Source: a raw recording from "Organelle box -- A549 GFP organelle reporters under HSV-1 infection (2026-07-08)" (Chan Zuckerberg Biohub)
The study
Live human lung adenocarcinoma cells (A549), each well carrying one GFP-tagged organelle marker, are left uninfected or given mCherry-tagged herpes simplex virus 1 (HSV-1) at MOI 3 and imaged on a spinning-disk confocal.

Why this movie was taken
It is one of 32 infected fields (wells B2, C2) for the TOMM20 marker, alongside 18 uninfected control fields (wells A2, D2). The collection was made systematically; this field was not chosen for what it shows and may be uneventful. Well B2, virus added. Top left: GFP-TOMM20 (mitochondrial outer membrane), a maximum projection that may not span the cells' whole depth. Top right: label-free phase, one plane. Bottom left: viral mCherry, a signal that fills infected cells, one plane. Bottom right: Hoechst (DNA), one plane. Seven frames, at 0, 3, 6, 9, 12, 15 and 18 h after virus addition; 0.351 µm per pixel. Fluorescence is shown with gamma 0.7 and fixed contrast, and the brightest parts can saturate. Bleaching, drift and focus are uncorrected. Cells can move, divide or detach unseen between frames. Fields of one well may overlap and are not independent replicates.

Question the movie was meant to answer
What, if anything, changes in the mitochondria, cell shape, nuclei and viral signal over 18 h after virus is added, and when?

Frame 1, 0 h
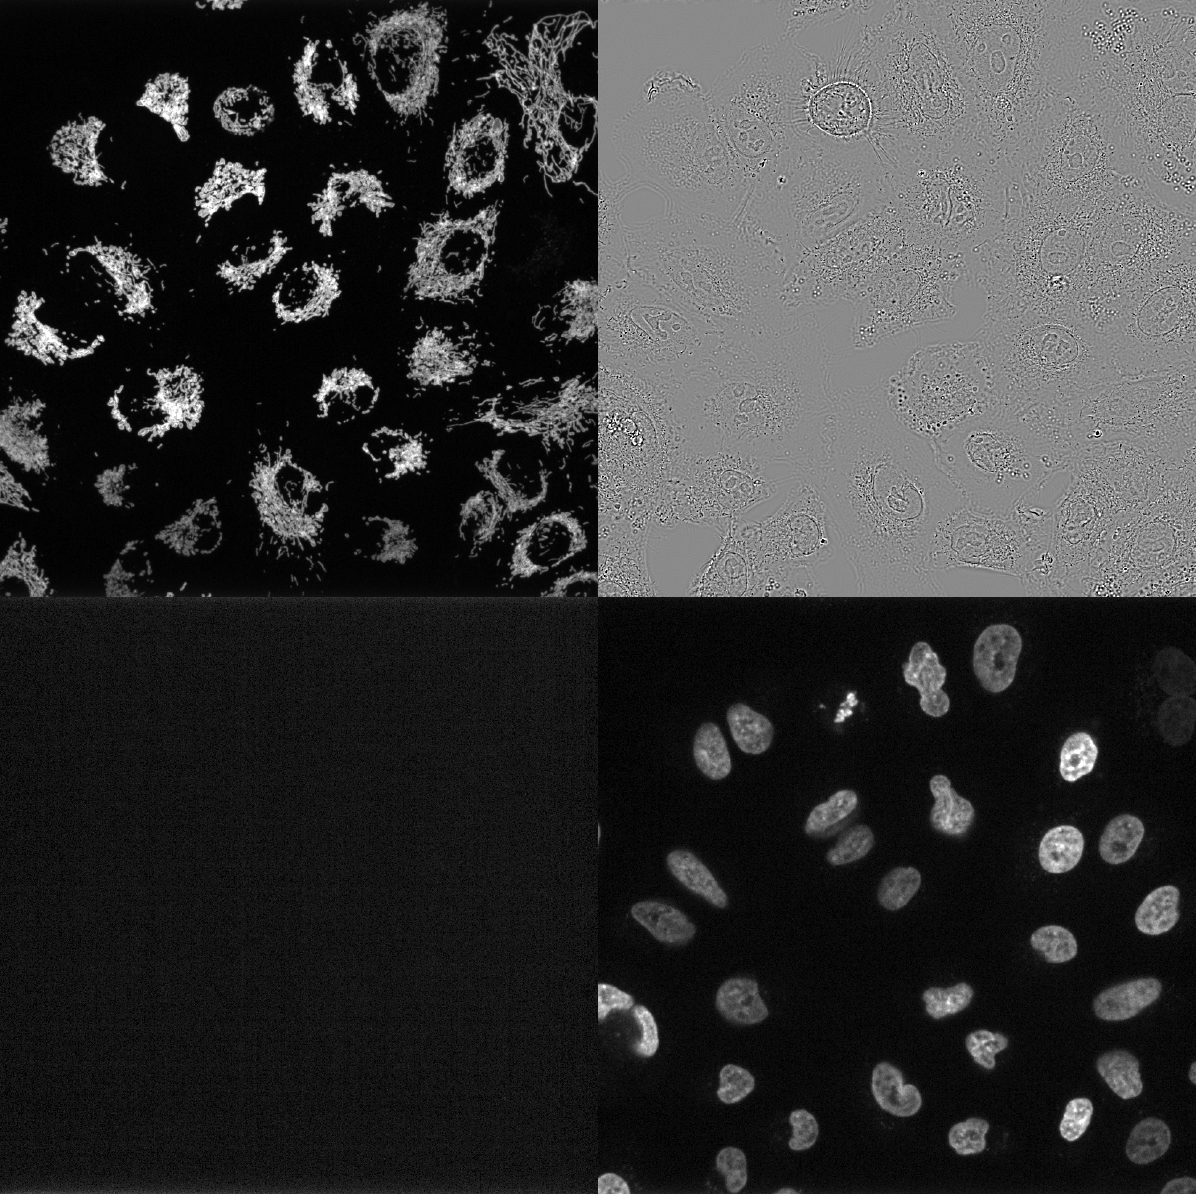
These A549 lung epithelial cells spread as a flat, loosely packed layer, each carrying a mitochondrial network that fuses, divides and travels along microtubules. TOMM20, a receptor of the outer-membrane import machinery, outlines that network. HSV-1 enters by membrane fusion, its capsids ride microtubules to the nuclear pores, and viral DNA is transcribed and copied in the nucleus, so the experiment asks when this takeover reaches mitochondria, nuclei and cell shape.

At 0 h no cell has detectable mCherry, as expected before viral genes are expressed; this cannot show whether virions have already bound or entered. The cells are already diverse. Many gather short, dense mitochondria into rings or one-sided crescents around the nucleus, while others, notably the cell at the upper right edge, extend long separate tubules. This spread, and the variation in GFP level, therefore predates any visible infection and is the baseline to judge against. Nuclei are mostly smooth ovals with textured chromatin and dark patches, probably nucleoli, though several are indented or lobed, also before infection. One cell is in mitosis: it has rounded up on retraction fibres, its chromosomes are condensed into a compact, irregular cluster, and mitochondria lie around them. The layer is thus alive and cycling, so later rounding will need to be separated from division.

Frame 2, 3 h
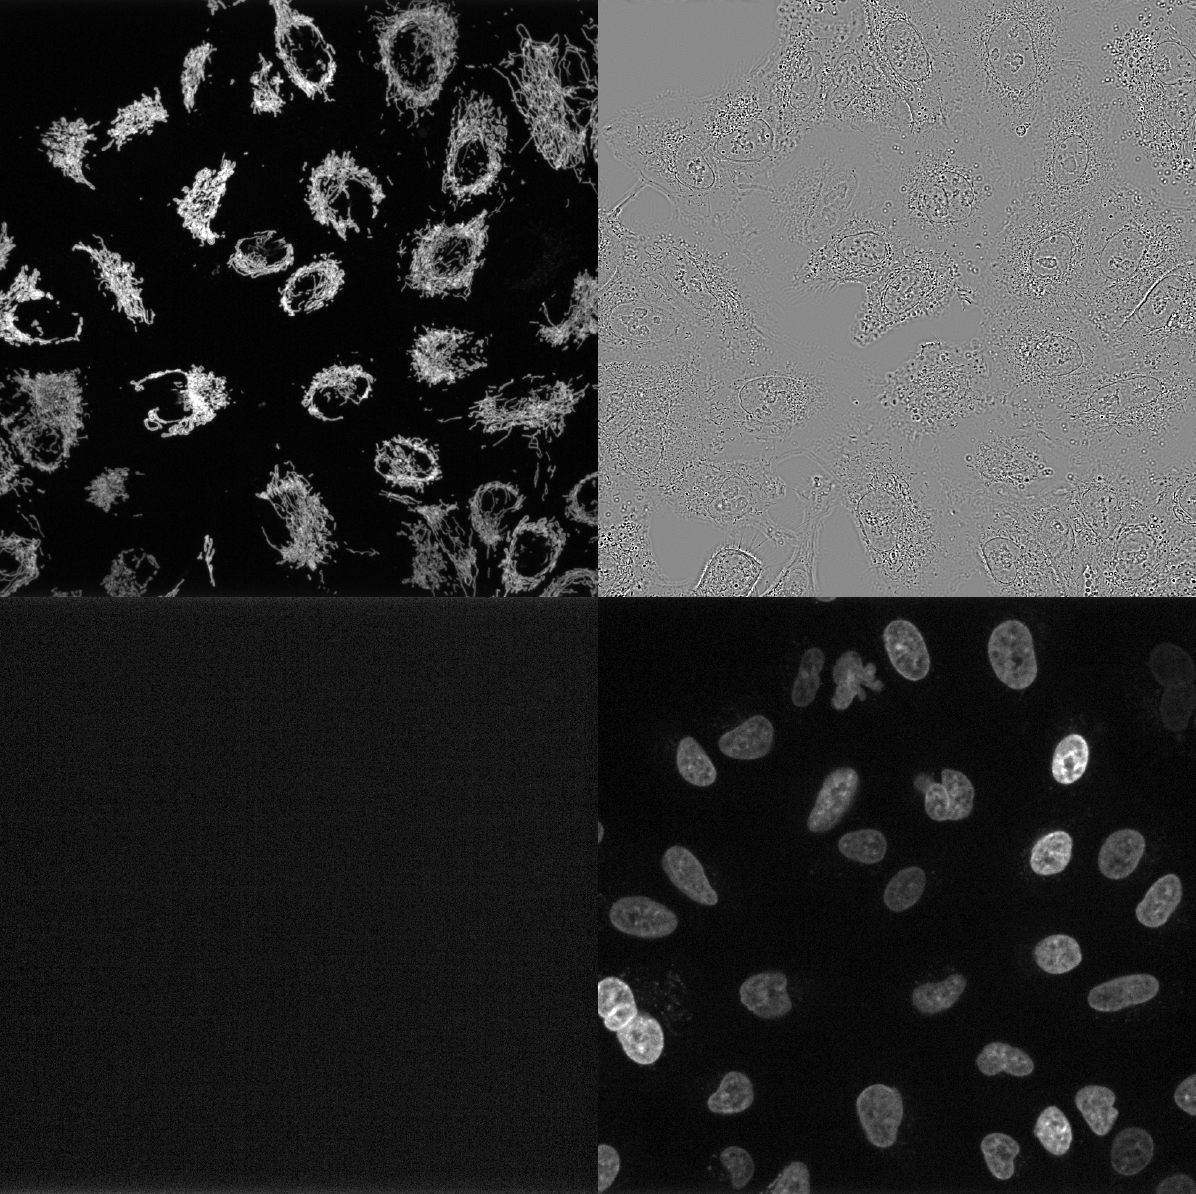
The mitochondria have shifted modestly from fission towards fusion in many cells. The short, beaded and loop-shaped mitochondria of 0 h have become longer, thinner tubules, clearest in the central neighbouring pair and in the large cell below them, although some crescents remain dense. Several indented nuclei, including that large cell's, are now smoother ovals. The 0 h state was therefore partly transient and makes a poor fixed baseline.

Recovery from handling, a medium change or cooling could do this, since such stresses can fragment mitochondria reversibly. However, three uninfected fields changed little or inconsistently over the same interval, while two other infected fields lengthened slightly too. That makes an early effect of the virus, or of the inoculum itself, at least as likely; the difference is small and few wells were compared. In a mouse model, the HSV-1 nuclease UL12.5 is reported to hyperfuse mitochondria (PMC8609356), so lengthening under infection has a precedent.

No cell shows mCherry yet. This fits an early stage before reporter accumulation, but does not exclude entry or immediate-early transcription. Cells remain spread, with no widespread rounding or chromatin margination. The mitotic cell is no longer rounded; a small elongated nucleus and a strongly lobed one lie where it was, probably its daughters, though three hours is too long to be sure.

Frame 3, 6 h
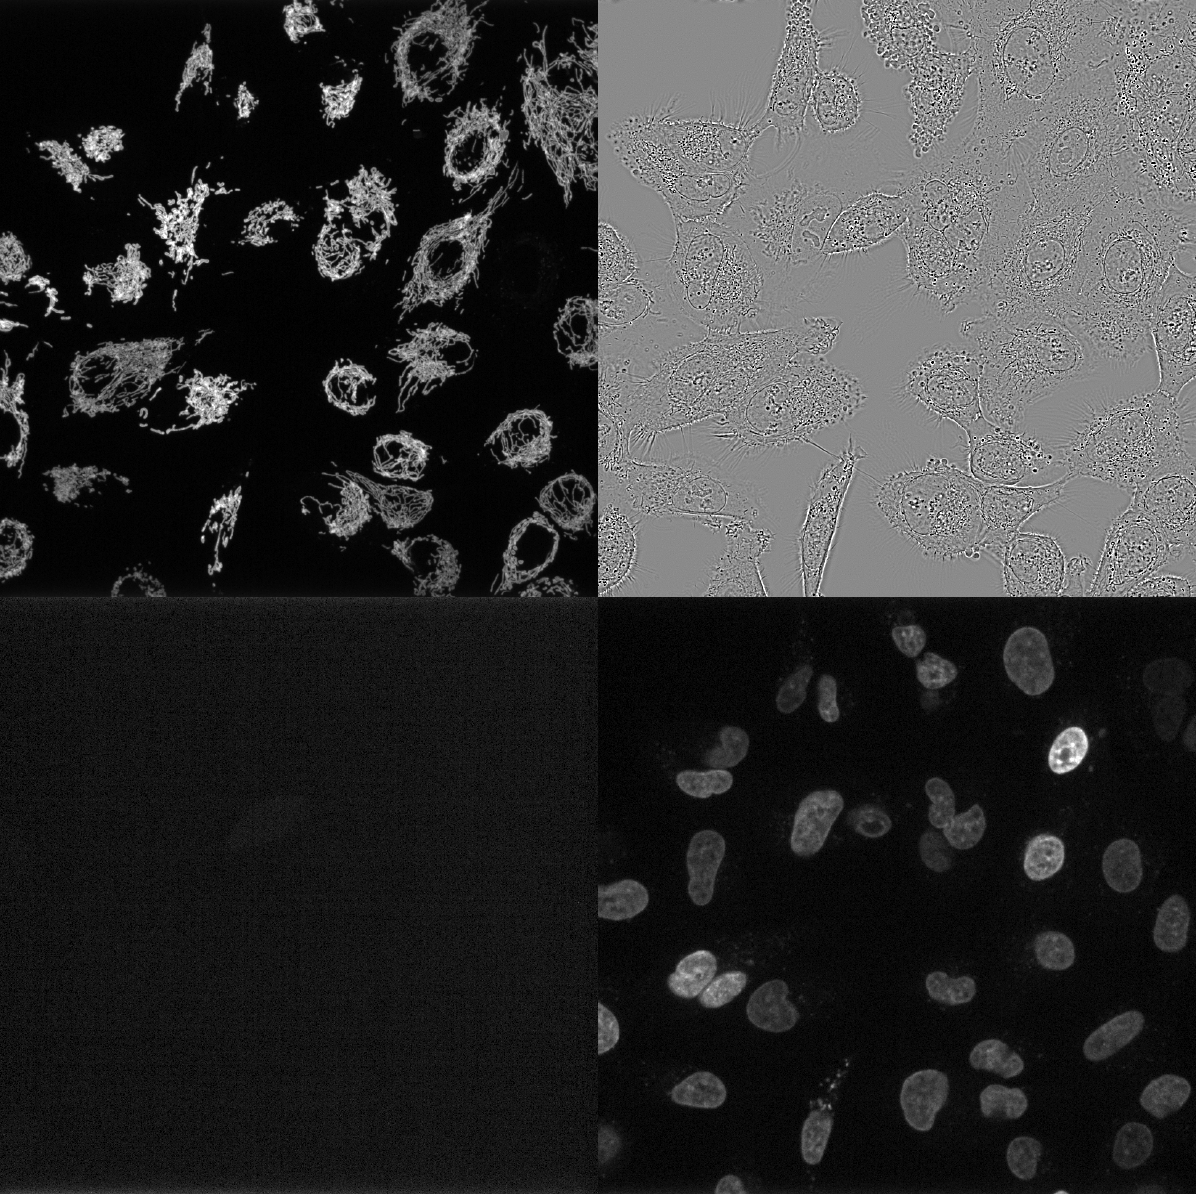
Viral gene expression has become detectable in one cell: a narrow, spindle-shaped cell in the upper middle now contains faint mCherry, the first in this field. Its small nucleus has DNA at the rim and in a central clump, with a darker zone between. That could be early chromatin displacement by viral replication compartments, though one plane of a shrunken nucleus cannot establish it. Its mitochondria are short, separate pieces in a one-sided crescent, so fission may be outpacing fusion there; its earlier identity is uncertain across the 3 h gap.

Many mCherry-negative cells have also pulled in their flat margins, leaving sharper edges, fine retraction fibres and wider gaps. Cells covered about nine tenths of the field at 3 h and about eight tenths now. Uninfected fields do the opposite over this interval, spreading and closing their gaps, and two other infected fields also lose cover. Increased contractility or weakened adhesion therefore probably follows virus addition and begins below reporter detection; ordinary migration or culture stress is a poorer explanation. Mitochondria do not follow one course: several of these cells keep long tubules, some stretched into cell extensions, while others hold compact clumps. Cell shape is therefore changing without a uniform mitochondrial collapse.

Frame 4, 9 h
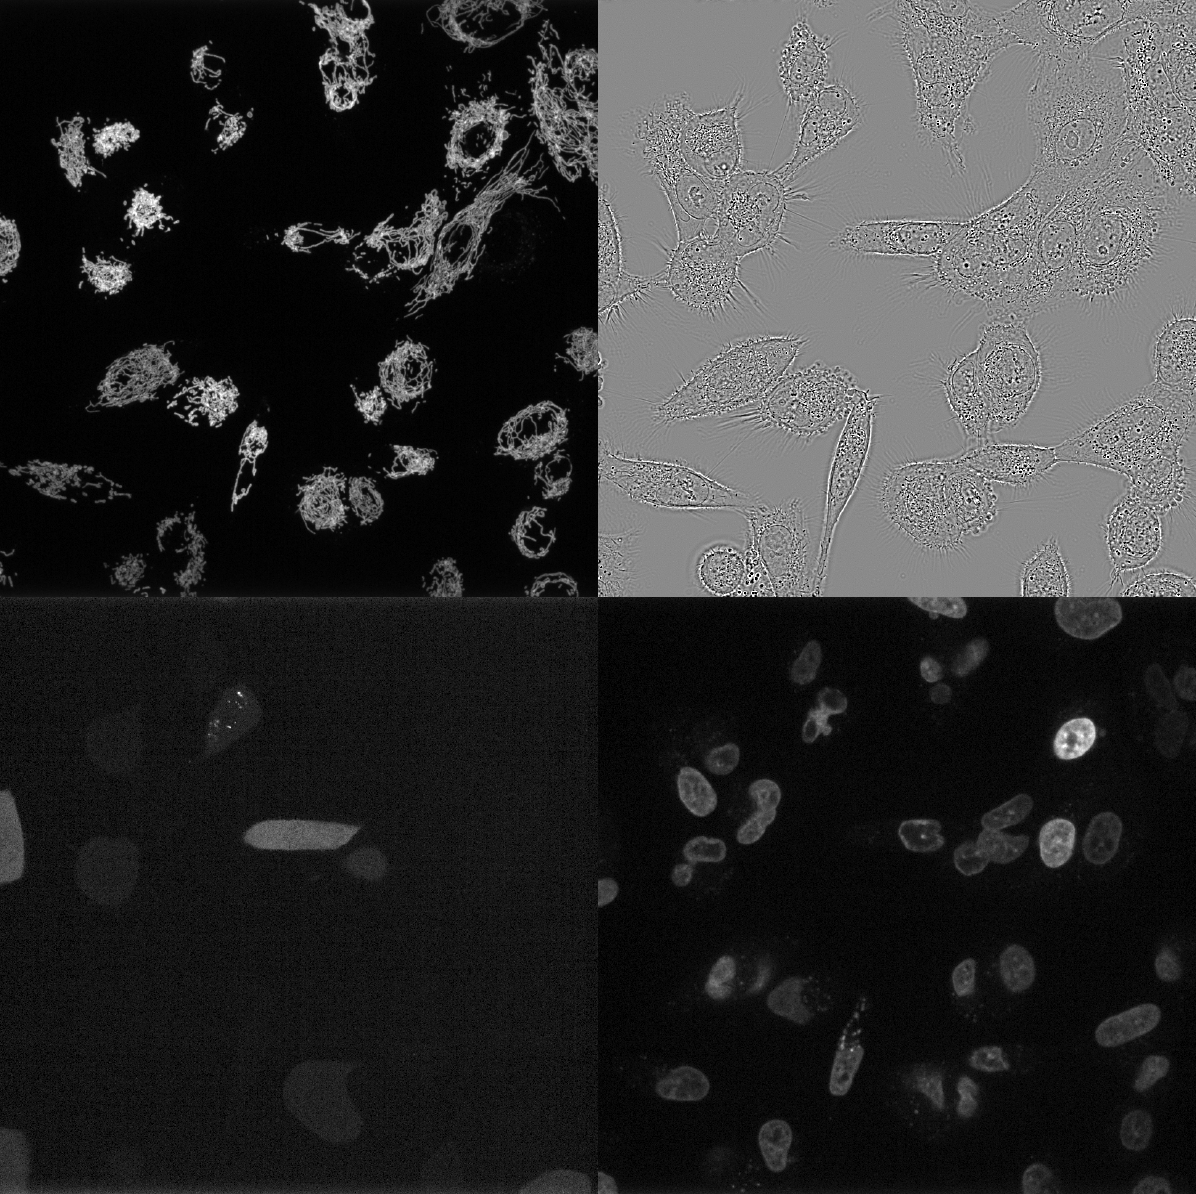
Viral gene expression has appeared across the field and intensified. The spindle-shaped cell of 6 h, apparently the same one now more elongated, is much brighter with mCherry, and about a dozen cells now show signal at very different levels, including one cut by the left edge and a small round one touching the spindle cell. Such staggered onset is known: even at MOI 5, onset can differ by more than 3 h between cells (PMC5671993). One upper cell also holds bright mCherry puncta, whose identity is unknown.

The spindle cell's nucleus keeps its DNA rim and central spot, consistent with growing replication compartments, and the small round cell's nucleus is rimmed too. In the large lower positive cell, a smooth oval nucleus has become smaller, irregular and blurred, though focus may contribute.

This is the layer's main contraction: cell cover drops from about four fifths of the field to two thirds, while uninfected fields stay nearly closed. At left, a negative cell between two faintly positive ones is equally contracted, with compact mitochondria and retraction fibres, so retraction is not confined to detectable expression. Mitochondria still lack one infected form. The spindle cell now has clusters at both nuclear ends joined by long tubules, which weakens my suggestion of sustained fission there. Several negative cells at upper right remain flat with extended networks.

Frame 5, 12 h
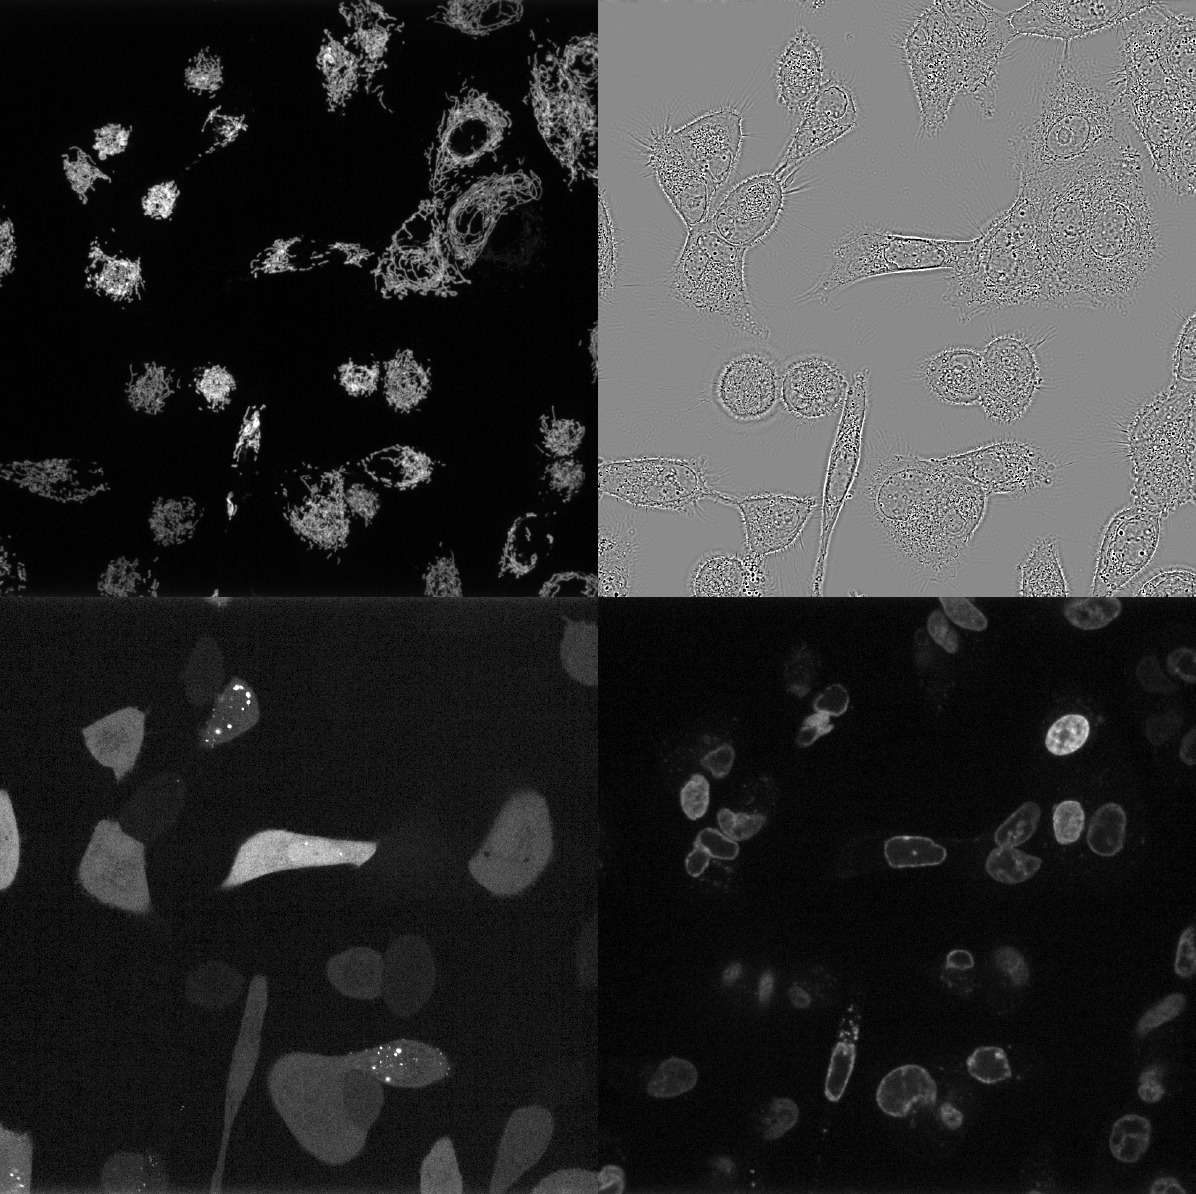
Infection has moved into a nuclear remodelling phase: about two dozen cells now contain mCherry, most cells already positive at 9 h are brighter, and several have DNA pressed into a thin rim around a dim interior. The spindle cell, the narrow cell below it, the large lower cell and its upper neighbour all show this. In other cells, expanding replication compartments push host chromatin to the nuclear edge in this way (PMC6832731). The large lower cell's nucleus is broad and sharply rimmed, so its apparent shrinkage at 9 h was probably focus.

Mitochondria now track infection better. In the large lower cell, looping tubules have become many short pieces, and the spindle cell's long connecting tubules are mostly gone, consistent with fission outpacing fusion. mCherry-negative cells at upper right keep long tubules and textured nuclei. The broad cell beside the spindle cell also keeps long tubules, although it now has a weak, blurred mCherry signal. The small round positive cell that lay between them at 9 h is no longer distinct; it may have fused with a neighbour, moved out of the plane or detached.

Shape remains a poorer guide. Two neighbouring spread cells have rounded, one faintly positive and one without detectable signal, both with shortened mitochondria; a newly positive cell at right stays flat. mCherry puncta, enlarged in the upper cell, now appear in others.

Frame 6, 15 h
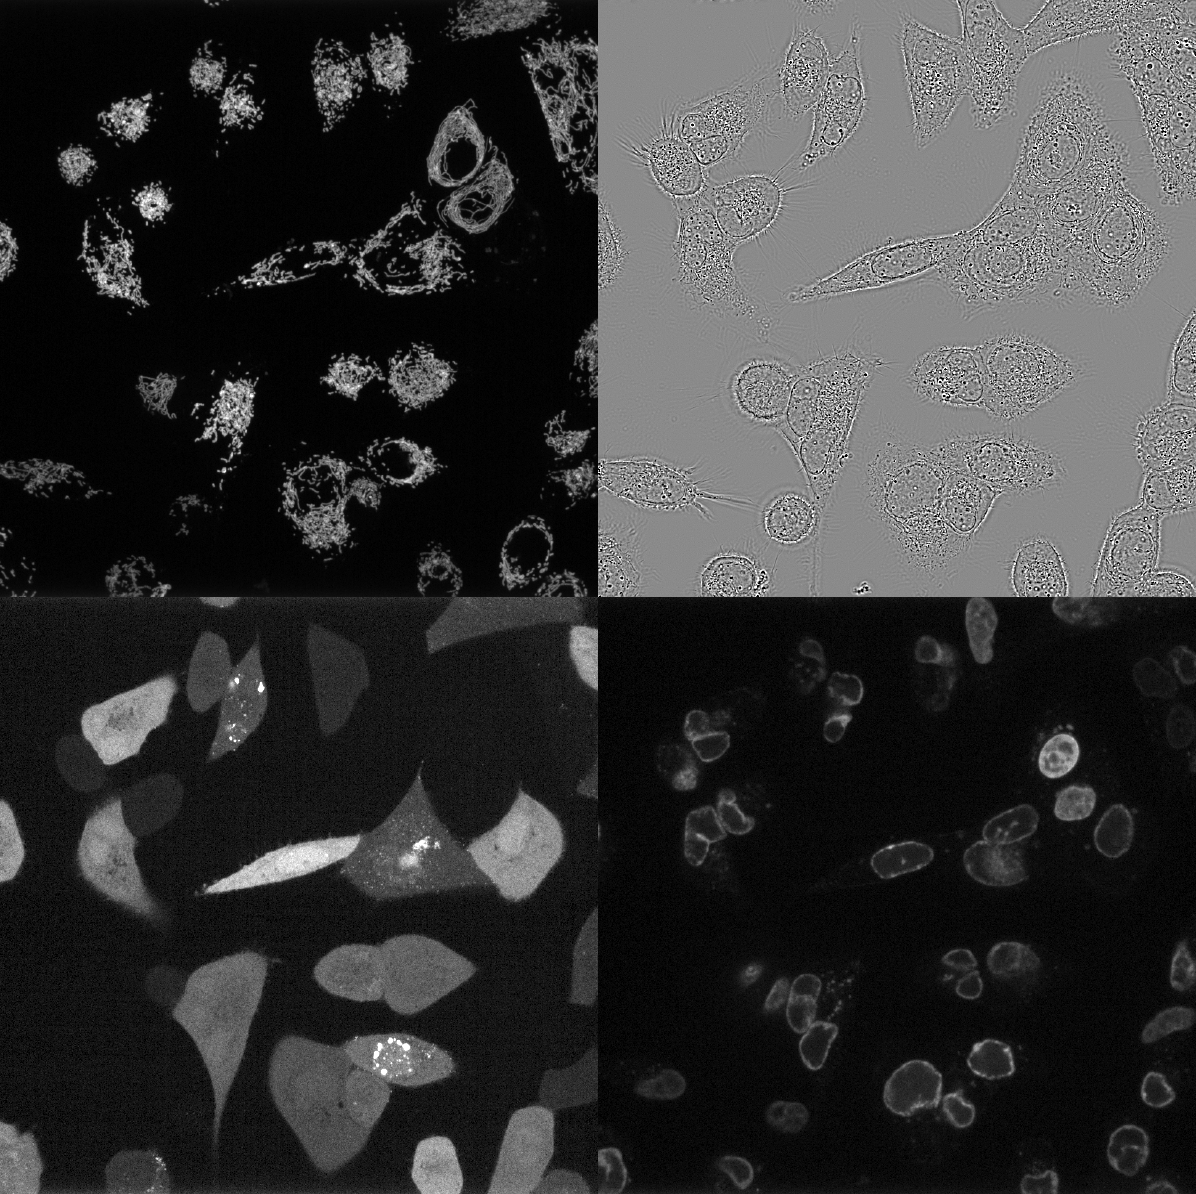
Infection continues to spread and mature: nearly thirty cells now contain mCherry, and DNA-rimmed nuclei have become common among them. The large lower cell's nucleus is rounder and emptier inside, with shortened mitochondria displaced around it, as expected if replication compartments keep expanding. The cell beside the spindle cell, barely positive at 12 h, now has clear diffuse mCherry and a bright cluster near its two nuclear profiles. Its long tubules have become thicker, shorter pieces, so the mitochondrial change came as expression rose, after the first faint signal.

Two neighbours without clear mCherry have instead drawn their mitochondria into concentric tubules around the nuclei without fragmenting; early infection or ordinary reorganisation could cause this.

Rounding is reversible: the central pair has flattened while gaining mCherry. Where a rounded cell adjoined the narrow positive cell, there is now one broad cell outline with several nuclear profiles and nearly even mCherry. The two differed about fivefold at 12 h, and the broad cell's two ends now match within about a sixth. HSV-1 glycoproteins can fuse cells, so this may be fusion, though overlap is possible. The other rounded cell stays round and has become faintly positive. A cell below, at most barely positive, has rounded.

